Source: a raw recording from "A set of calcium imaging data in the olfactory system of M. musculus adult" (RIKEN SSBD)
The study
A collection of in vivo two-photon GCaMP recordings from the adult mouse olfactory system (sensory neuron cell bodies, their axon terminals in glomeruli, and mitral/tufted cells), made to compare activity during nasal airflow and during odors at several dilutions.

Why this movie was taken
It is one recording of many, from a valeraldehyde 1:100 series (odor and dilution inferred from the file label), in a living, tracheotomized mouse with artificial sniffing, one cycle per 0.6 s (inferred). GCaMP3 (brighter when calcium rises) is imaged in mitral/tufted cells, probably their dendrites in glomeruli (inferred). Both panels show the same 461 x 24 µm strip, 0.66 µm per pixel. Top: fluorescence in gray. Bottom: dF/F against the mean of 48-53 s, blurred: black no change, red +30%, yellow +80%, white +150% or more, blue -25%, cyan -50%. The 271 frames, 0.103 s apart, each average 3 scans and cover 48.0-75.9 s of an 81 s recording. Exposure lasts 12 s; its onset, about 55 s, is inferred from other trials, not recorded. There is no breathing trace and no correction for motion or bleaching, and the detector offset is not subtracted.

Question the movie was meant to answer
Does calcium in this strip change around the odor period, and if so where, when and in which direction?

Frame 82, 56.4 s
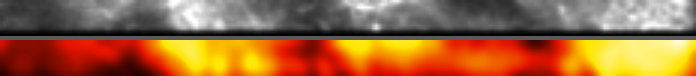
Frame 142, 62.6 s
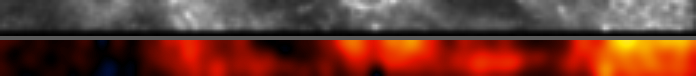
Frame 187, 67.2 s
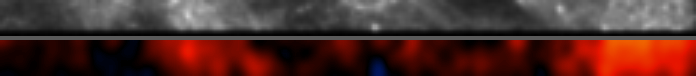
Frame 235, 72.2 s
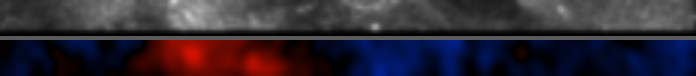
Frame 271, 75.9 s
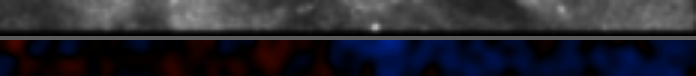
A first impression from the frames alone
OFF pulses fall at a different sniff phase from the odor pulses of the same tufts. From my earlier trace reading: after odor these tufts still pulse once per sniff, but about 0.2 s later in the cycle than during odor, a third of a 0.6 s cycle. A weaker copy of the same input would normally keep a similar phase. Inference: either low-concentration sensory input arrives later in each sniff (latency shortening with concentration is well established in this system), or the OFF rhythm is rebound after a sniff-locked inhibitory volley. The first idea predicts a gradual drift of phase during washout, the second a sudden jump.

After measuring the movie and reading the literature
After-odor pulses come later in each sniff
In one patch of mouse smell-centre dendrites, in all four repeat recordings of one field, calcium pulses that continue once per sniff after the odor ends peak about 0.16-0.22 s later in the 0.6 s sniff cycle than the pulses made during the odor.

Three deciding tests could not be run: other dilutions, unaveraged scans and recorded airflow. What follows describes one tuft region in one field, in four repeat trials.

During valeraldehyde, dendritic tufts of mitral/tufted cells brighten once per artificial sniff. When odor ends, the centre and right tufts fall quickly, while the bright tuft on the left keeps pulsing for about 7 s. Do those pulses fall at the same moment of the sniff?

In 4 of 4 trials they do not. They peak 215 ms later in the main movie and 177, 163 and 224 ms later in the others, about a third of the cycle. Outside the two transition sniffs, the single-sniff phases of the two periods never overlap. That part is seen.

The clock seems sound: the centre keeps the same period after odor. Detrending, background light and a zero-shift injection do not produce the lag. Three-scan averaging does not either: simulated shifts come back within about 18 ms. Motion is small in two trials and poorly measured in the other two; y and depth motion were not measured. The file excerpt covers both periods on one clock.

The large lag belongs to this tuft, but it is not the only phase change. Centre strips lag 30-93 ms in all trials and a dim patch moves about 150-160 ms earlier. Any explanation must allow different glomeruli to shift by different amounts and signs.

The reader proposed that washout predicts drift and rebound predicts a jump. Both appear. Most of the change takes two to three sniffs; then the phase slides 9-16 ms per sniff in 3 of 4 trials. In two trials lateness starts before odor end, which fits neither cleanly. The lag is not simply weakness: mean calcium is as high or higher after odor in 3 of 4 trials, within-odor pulses show no consistent link between weakness and lateness, and the lag remains at matched amplitude in 3 of 3 testable trials. These results count against my favoured account.

I still slightly favour lingering odor with release from suppression (45%) over rebound (30%) and mixed dendrites (20%). All three are inference.

The nearest paper opened, PMC7378796, shows putative mitral cells firing about 62 ms earlier with odor than before it; PMC4672005 shows small delays with dilution and adaptation; PMC3578271 shows OFF responses. What remains new is the sniff phase of pulses after odor end in the same tuft. The probable source, Iwata et al. 2017, was not readable, so absence from print is weakly established. A dilution series in the same tuft would decide it: if weak odor alone gives the late phase, this is ordinary latency.

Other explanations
1. Rebound or disinhibition after sniff-locked inhibition, about 30%. For: most of the change within 2-3 sniffs; pulse amplitude dips in movies 14 and 15 (0.016 at 67.0 s, 0.033 at 67.6 s); no drive dependence during odor. Against: later drift in 3 of 4, and phase already later or scattered from about 63-64 s, before odor end, in movies 12 and 13. The dip may only mean that drive paused for a sniff.
2. Mixed early and late dendrites or cell types, about 20%. For: putative mitral cells fire earlier with stronger odor excitation (269 to 207 ms), putative tufted cells do not (PMC7378796); scatter before odor end in movie 12. Against: pulse maps coincide, although intermingled dendrites would not be resolved.
3. Artefact of pump, motion, stray light, detrending, averaging or indicator, about 5%. Against: centre clock, background subtraction, injection, simulation, matched amplitude. Remaining gap: airflow, y and depth motion not measured.

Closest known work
Nearest: PMC7378796 (opened): putative mitral cells fire earlier in the sniff with stronger odor excitation (269 to 207 ms, about 62 ms); putative tufted cells do not. Same: sniff phase of output neurons depends on odor drive. Differs: odor versus pre-odor, spikes, smaller shift, no after-odor pulses in the passages read. Left as new: the phase of persistent pulses after odor end in the same tuft, 163-224 ms later.
PMC4672005 (opened): lower concentration and adaptation delay responses, medians about 3-24 ms. Same direction; smaller, no odor-end test in the passages read.
PMC6397952 (opened): history-dependent responses to concentration steps. Differs: spike counts at 2-fold steps, not sniff phase after odor removal.
PMC3578271 (opened): OFF responses in 3% of juxtaglomerular cells and 2% of responding glomerular regions; no sniff phase in the passages read.
PMC8059884 (opened): glutamate input can return slowly after odor and latency varies between glomeruli; no odor versus after-odor phase comparison seen.
PMC3610170 (opened): sniff bursts can mimic offset responses in awake mice; unlikely under a fixed artificial rhythm.
PMC8127944, PMC6597857 (opened): nothing matching in the passages read.
Iwata et al. 2017: not available.

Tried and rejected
Pump period change: same period in the centre. Detrending, averaging, stray light: tested, too small. A uniform after-odor delay: rejected, since regions shift by different amounts and signs. Phase set by pulse amplitude: no consistent relation during odor, shift persists at matched amplitude in 3 of 3 testable trials. Mean-dF/F matching is consistent in 4 of 4 but rests on 3, 1, 2 and 4 after-odor sniffs, so weak. Pure drift: rejected as sole account. Pure jump: incomplete. My earlier wording that the change was confined to the tuft was too strong: centre strips lag by 30-93 ms and a dim patch moves earlier. Not runnable: dilution series, 34 ms scans, airflow trace, other animals.

